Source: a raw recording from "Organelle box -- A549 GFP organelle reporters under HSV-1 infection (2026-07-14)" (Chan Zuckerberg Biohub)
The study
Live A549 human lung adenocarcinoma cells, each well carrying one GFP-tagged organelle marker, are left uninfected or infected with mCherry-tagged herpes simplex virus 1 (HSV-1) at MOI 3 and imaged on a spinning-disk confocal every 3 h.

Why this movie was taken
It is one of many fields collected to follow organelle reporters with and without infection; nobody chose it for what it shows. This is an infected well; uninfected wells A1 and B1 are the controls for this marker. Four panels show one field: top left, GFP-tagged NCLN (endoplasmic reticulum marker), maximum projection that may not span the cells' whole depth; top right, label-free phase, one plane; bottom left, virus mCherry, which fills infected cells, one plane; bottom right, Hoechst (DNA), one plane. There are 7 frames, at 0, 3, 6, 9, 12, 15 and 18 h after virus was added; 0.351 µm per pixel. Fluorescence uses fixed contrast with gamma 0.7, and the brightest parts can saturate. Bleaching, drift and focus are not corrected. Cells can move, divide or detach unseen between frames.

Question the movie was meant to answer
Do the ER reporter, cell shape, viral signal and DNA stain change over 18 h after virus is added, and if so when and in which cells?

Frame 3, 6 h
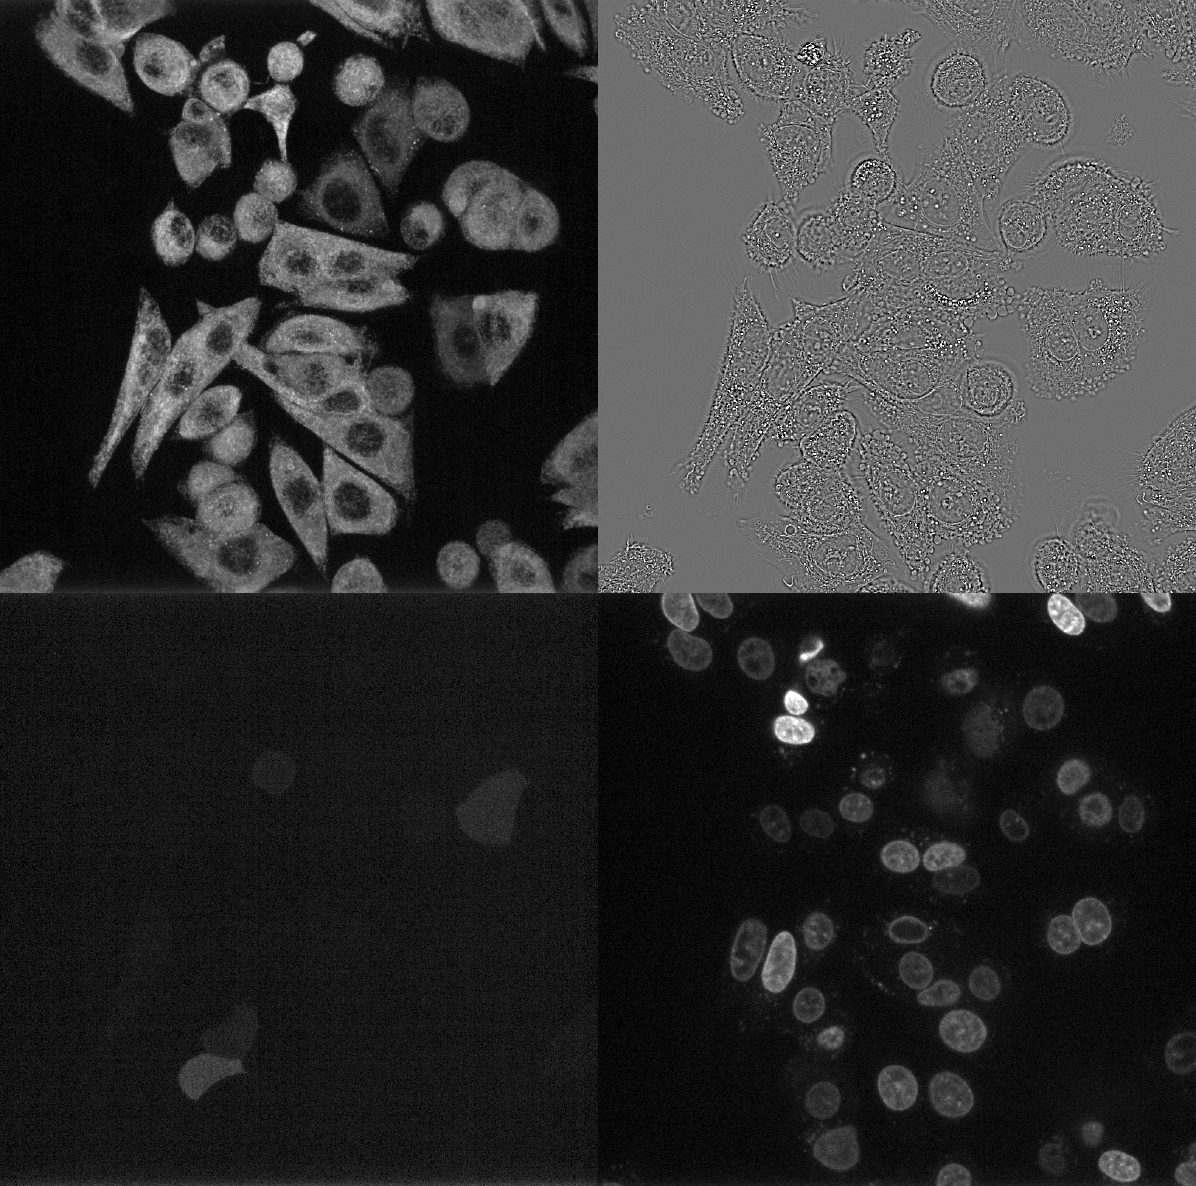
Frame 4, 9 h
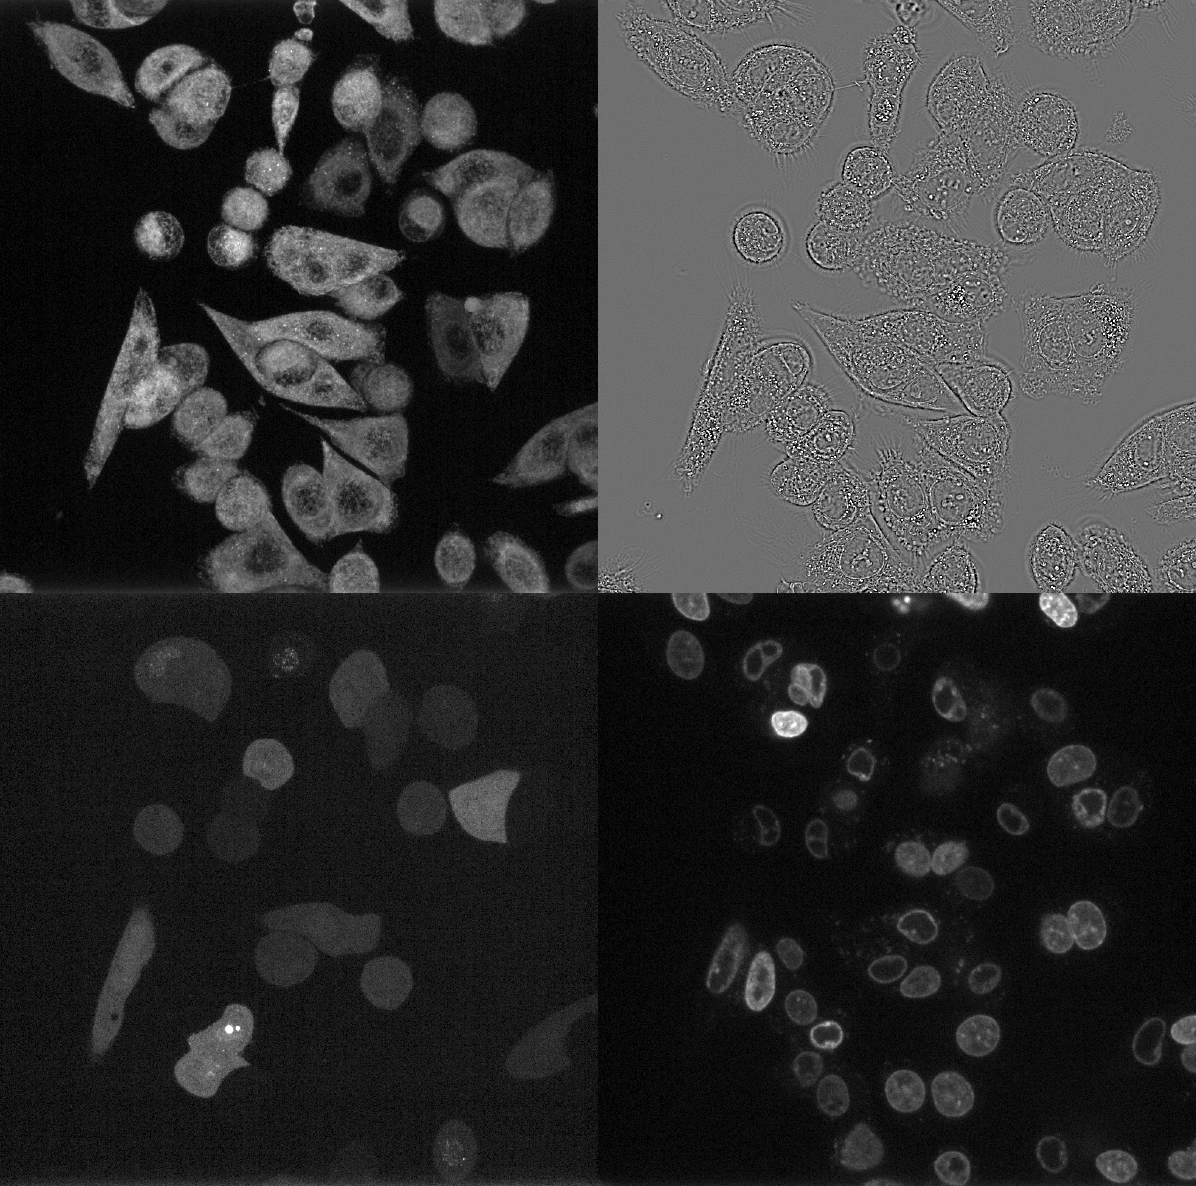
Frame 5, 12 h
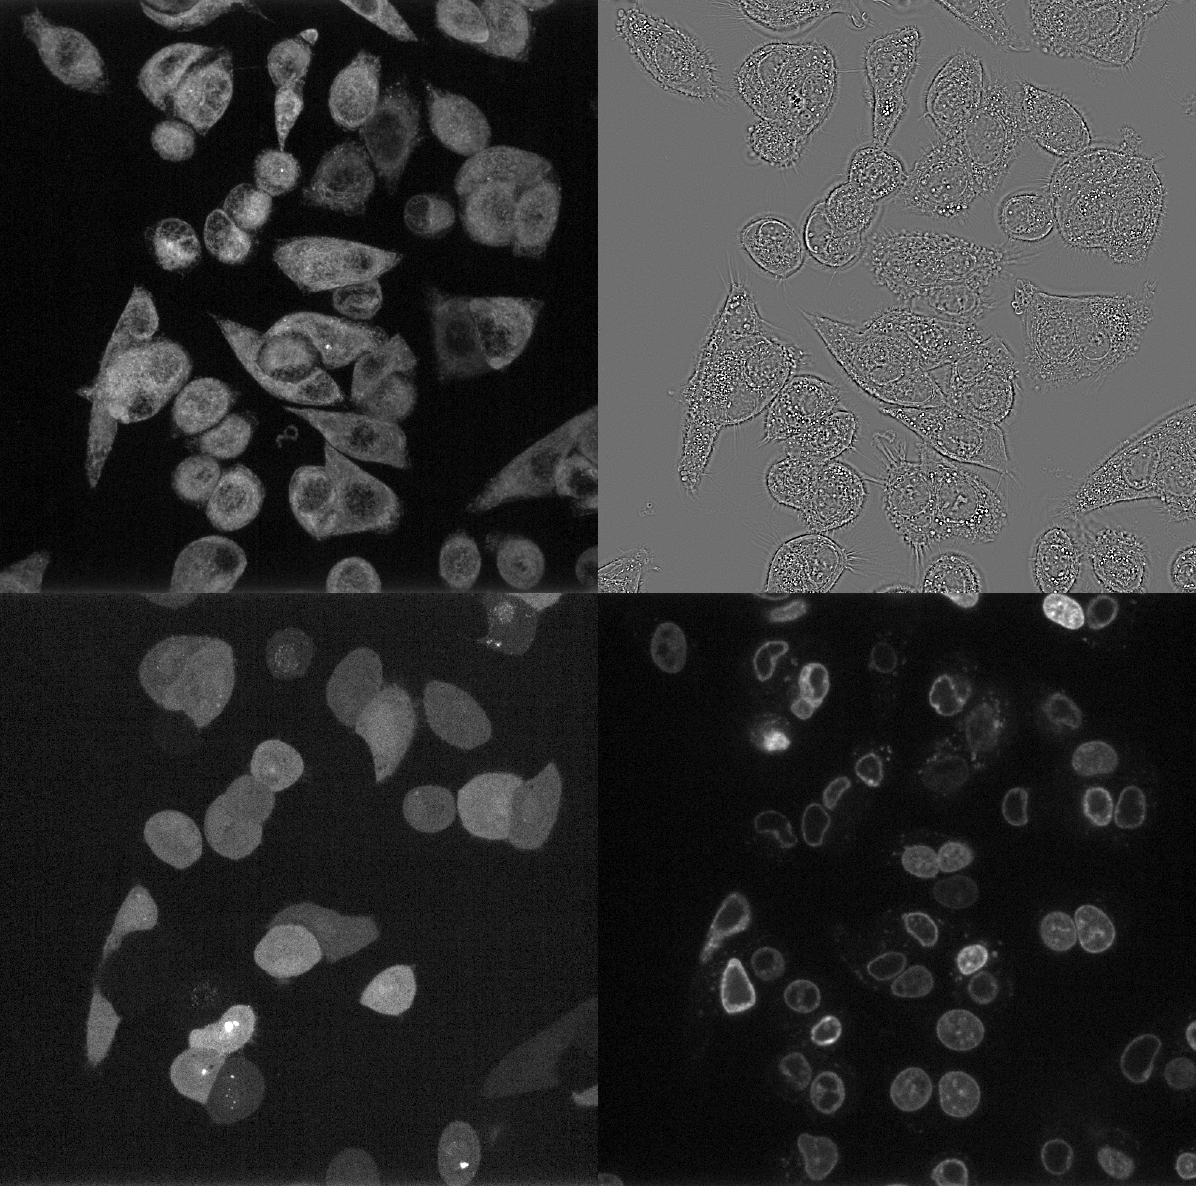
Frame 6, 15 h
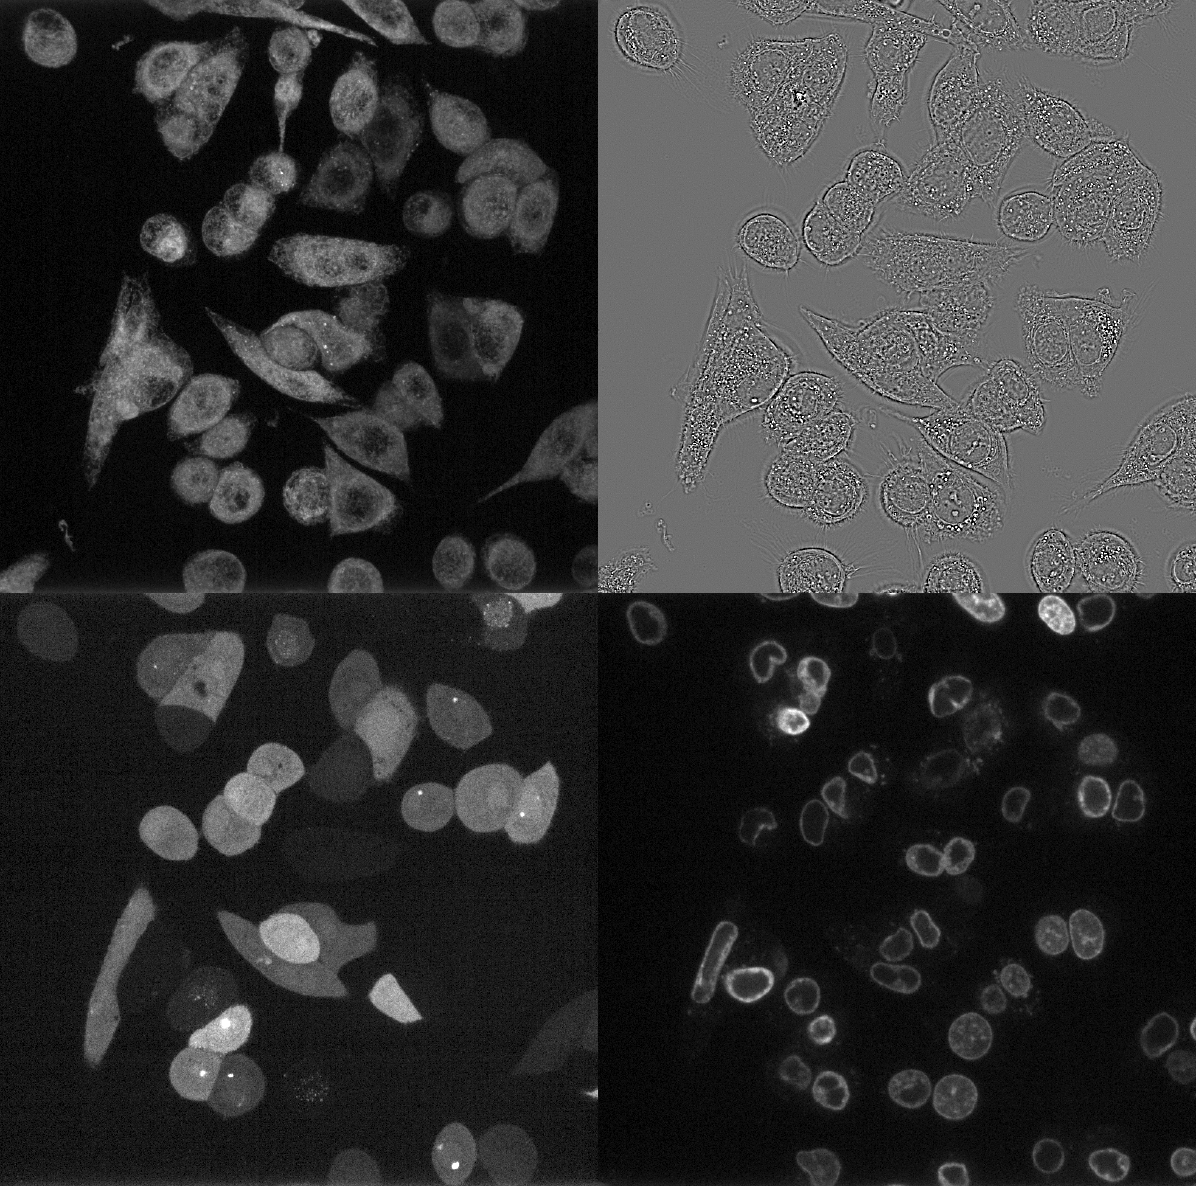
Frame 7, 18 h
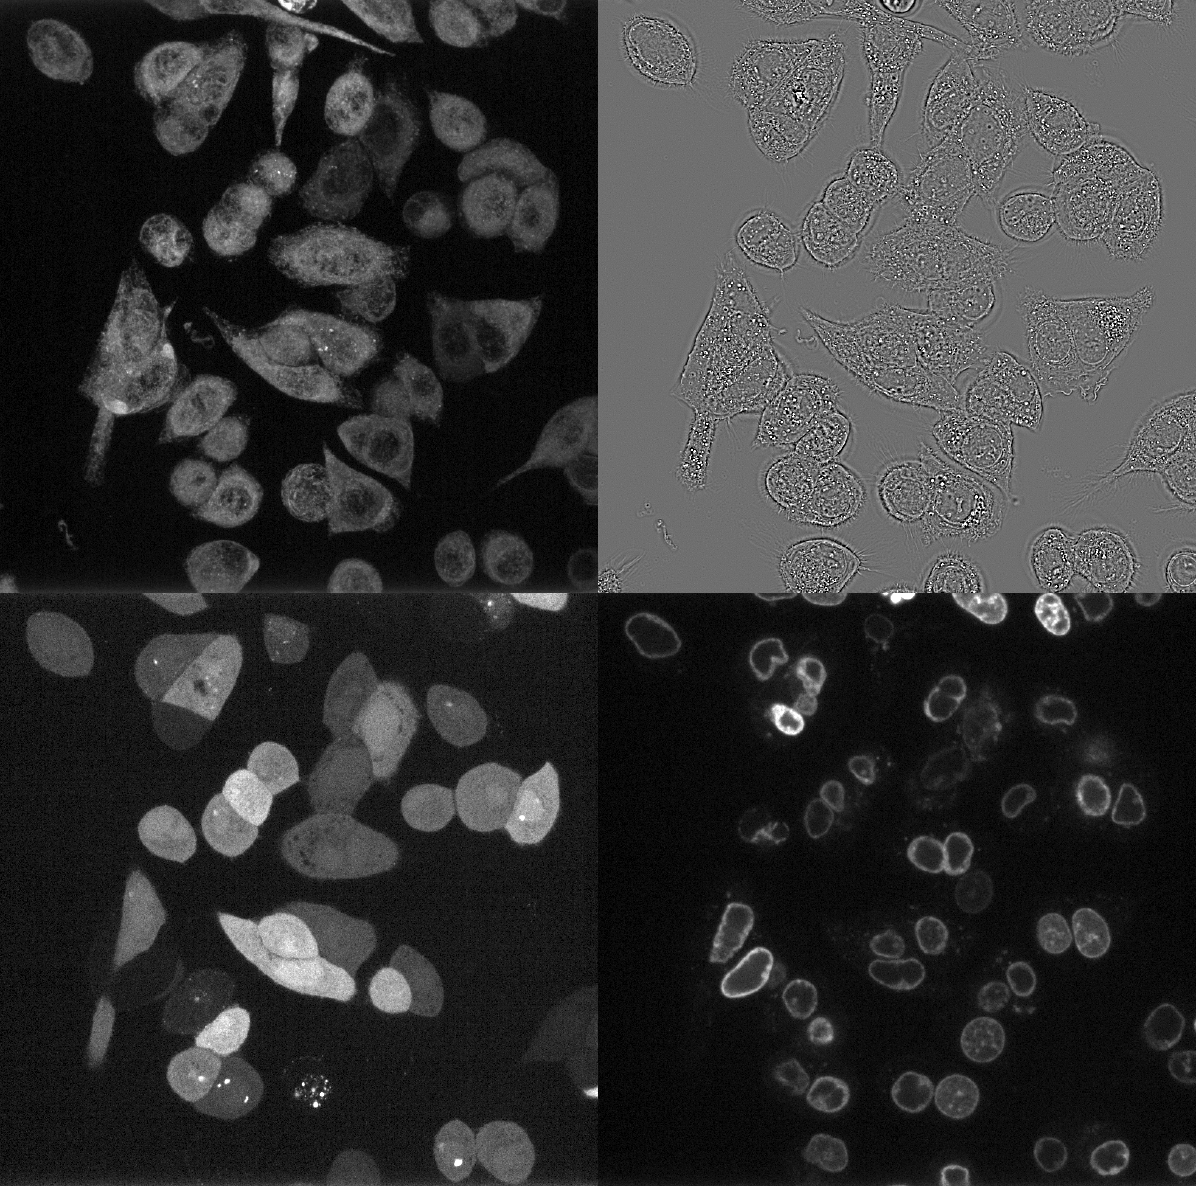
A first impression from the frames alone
Coarse mCherry puncta brighten over a nucleus without diffuse filling. Seen: puncta over this nucleus become bright and coarse by 18 h while its cytoplasm stays at background, and the nucleus looks hollower. Most other positive cells fill diffusely. A lower-left cell also showed puncta at 12 h before faint filling at 15 h. Inference: tagged protein may concentrate at assembly or replication sites before excess fills the cell; aggregates, or a cell that has lost its soluble protein, are alternatives.

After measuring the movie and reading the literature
Viral red dots in one nearly dark cell
In one herpes-infected lung cell the virus's red label gathered as bright dots inside the nucleus between 12 and 18 hours while the rest of the cell stayed almost dark; most infected cells instead filled evenly with red from the start.

What could not be tested comes first. The tagged protein is unnamed, and no capsid stain, permeability dye, mCherry z-stack or faster imaging exists here, so every statement on mechanism is inference. The measured order of events also goes against the first reader's general reading: of 56 linked newly positive nuclei, 46 began diffuse and 10 punctate, and of the 19 dimmest, 16 began diffuse.

The event itself is real. In one cell, mCherry is absent at 9 and 12 h, appears as fine dots at 15 h and is coarse and partly saturated at 18 h. At 18 h, 11 of 11 bright dots lie inside the Hoechst outline; at 15 h, 5 of 6. Cytoplasm reads 6 then 4 units, against a 99th percentile of 4.0 in 538 uninfected nucleus-frames, though a hand-drawn ring gives 8-9. It is nearly dark, not empty. Hoechst interior falls from 62 to 37 while the rim ends unchanged, so the nucleus does hollow.

Projection cannot have made the dots: mCherry and Hoechst are single planes. Debris and autofluorescence are unlikely, since no uninfected nucleus exceeds spot contrast 15. Leakage is unlikely because no filled state precedes the dots, but 3 h gaps leave room for it.

Nuclear dots recur in 3 of 3 other infected movies and 0 of 2 uninfected ones. The dark cytoplasm does not recur: the target supplies the only 2 of 49 punctate nucleus-frames with cytoplasm at noise. The nearest case, in D1_2, has seven spots with cytoplasm at 10, then fills to 71. The lower-left cell cited by the first reader was already faintly filled.

The likeliest cause is a capsid-incorporated fusion such as VP26-mCherry held in nuclear capsid clusters or protein aggregates. Five faint specks at this cell's edge at 18 h (0.07 expected from empty background) fit labelled virions, but may be virus adsorbed from neighbours. Dots did not avoid chromatin across 60 nucleus-frames (0.49, p=0.79), unlike published VP26-mCherry capsids (PMC8673650). Tagged VP26 is also known to aggregate in nuclei, often without capsids (PMC3432071), and these pixels cannot separate the two.

The finding is best seen as an ordinary behaviour of capsid-tagged HSV-1, if that is what this virus is. What remains new is one cell, over two frames, whose foci brightened without visible filling.

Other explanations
1. Leaky cell that lost soluble mCherry: about 5%. No fill at 9 or 12 h, outline and retraction fibres intact. Filling and leaking between frames is not excluded; no permeability dye.
2. Lysosomes, debris, autofluorescence: under 3%. 11 of 11 bright dots are intranuclear at 18 h; none in 538 uninfected nucleus-frames.
3. Another focal nuclear viral protein, or partly aggregating mCherry: about 25%. Supported by the predominantly diffuse start (46 of 56) and lack of chromatin avoidance; edge specks weigh only weakly against it.
4. Capsid clusters versus empty VP26 aggregates: split within the best explanation; 0.351 um pixels cannot decide. Coarsening fits either.
5. Mixed virus stock: about 5%. Some cells show both patterns; not tested.
6. Cytoplasm out of plane: under 5%. Neighbouring filled cells and this cell's edge specks are visible in the same plane; no z-stack of mCherry.

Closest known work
PMC8673650 (opened in part) is nearest: HSV-1 VP26-mCherry, live Hoechst, spinning disk, Vero, 4/8/12 h. Same: red nuclear dots as chromatin moves to the rim; its Fig 1A caption describes such images. Differs: fixed time points and 40 s recordings of mobile capsids; the parts read do not follow one cell from dots to filling.
PMC3432071 (opened in part): tagged VP26 forms nuclear aggregates, often without capsids, increasing with time and depending on tag and cell type. Differs: mainly fixed cells, no A549 in the parts read.
PMC5773220 (passages): CheVP26 reporter; VP26 cannot enter the nucleus on its own import signal.
PMC5977239 (passages): HSV-2 VP26-mNeonGreen gives nuclear, punctate, membrane and whole-cell fluorescence.
PMC7948757 (passages): live staging; gC-mCherry goes to envelopment sites, not nuclear dots.
PMC6570482, PMC10374626 (search abstracts only): strong cell-to-cell variation in HSV-1 infection.
Left as new: only the timing in one cell, foci brightening for 3 h with cytoplasm near the detection limit.

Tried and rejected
- Dots-first as a general order: rejected. 46 of 56 first appearances diffuse; 16 of 19 among the dimmest.
- Chromatin avoidance across punctate nuclei: not found (0.49, p=0.79).
- Edge-band speck counts as proof of virions: rejected for whole fields. Infected movies give 4.4-7.4 per 1000 px but bright cell borders themselves may add peaks, and uninfected give 0.43-0.82.
- Edge-distance measure in a check is flawed inside dim GFP holes: two nuclear dots read as near an edge. A check fills holes.
- Whole-field spot counts at threshold 15 are mostly noise (45-73 per field, uninfected).
- First segmentation returned nothing; rerun in a check.
- The cell at (287,45) could not be tracked automatically; by eye, dots with faint fill at 9 h.
- Nearest-neighbour links under 15 px miss cells that moved further, including the D1_2 example.

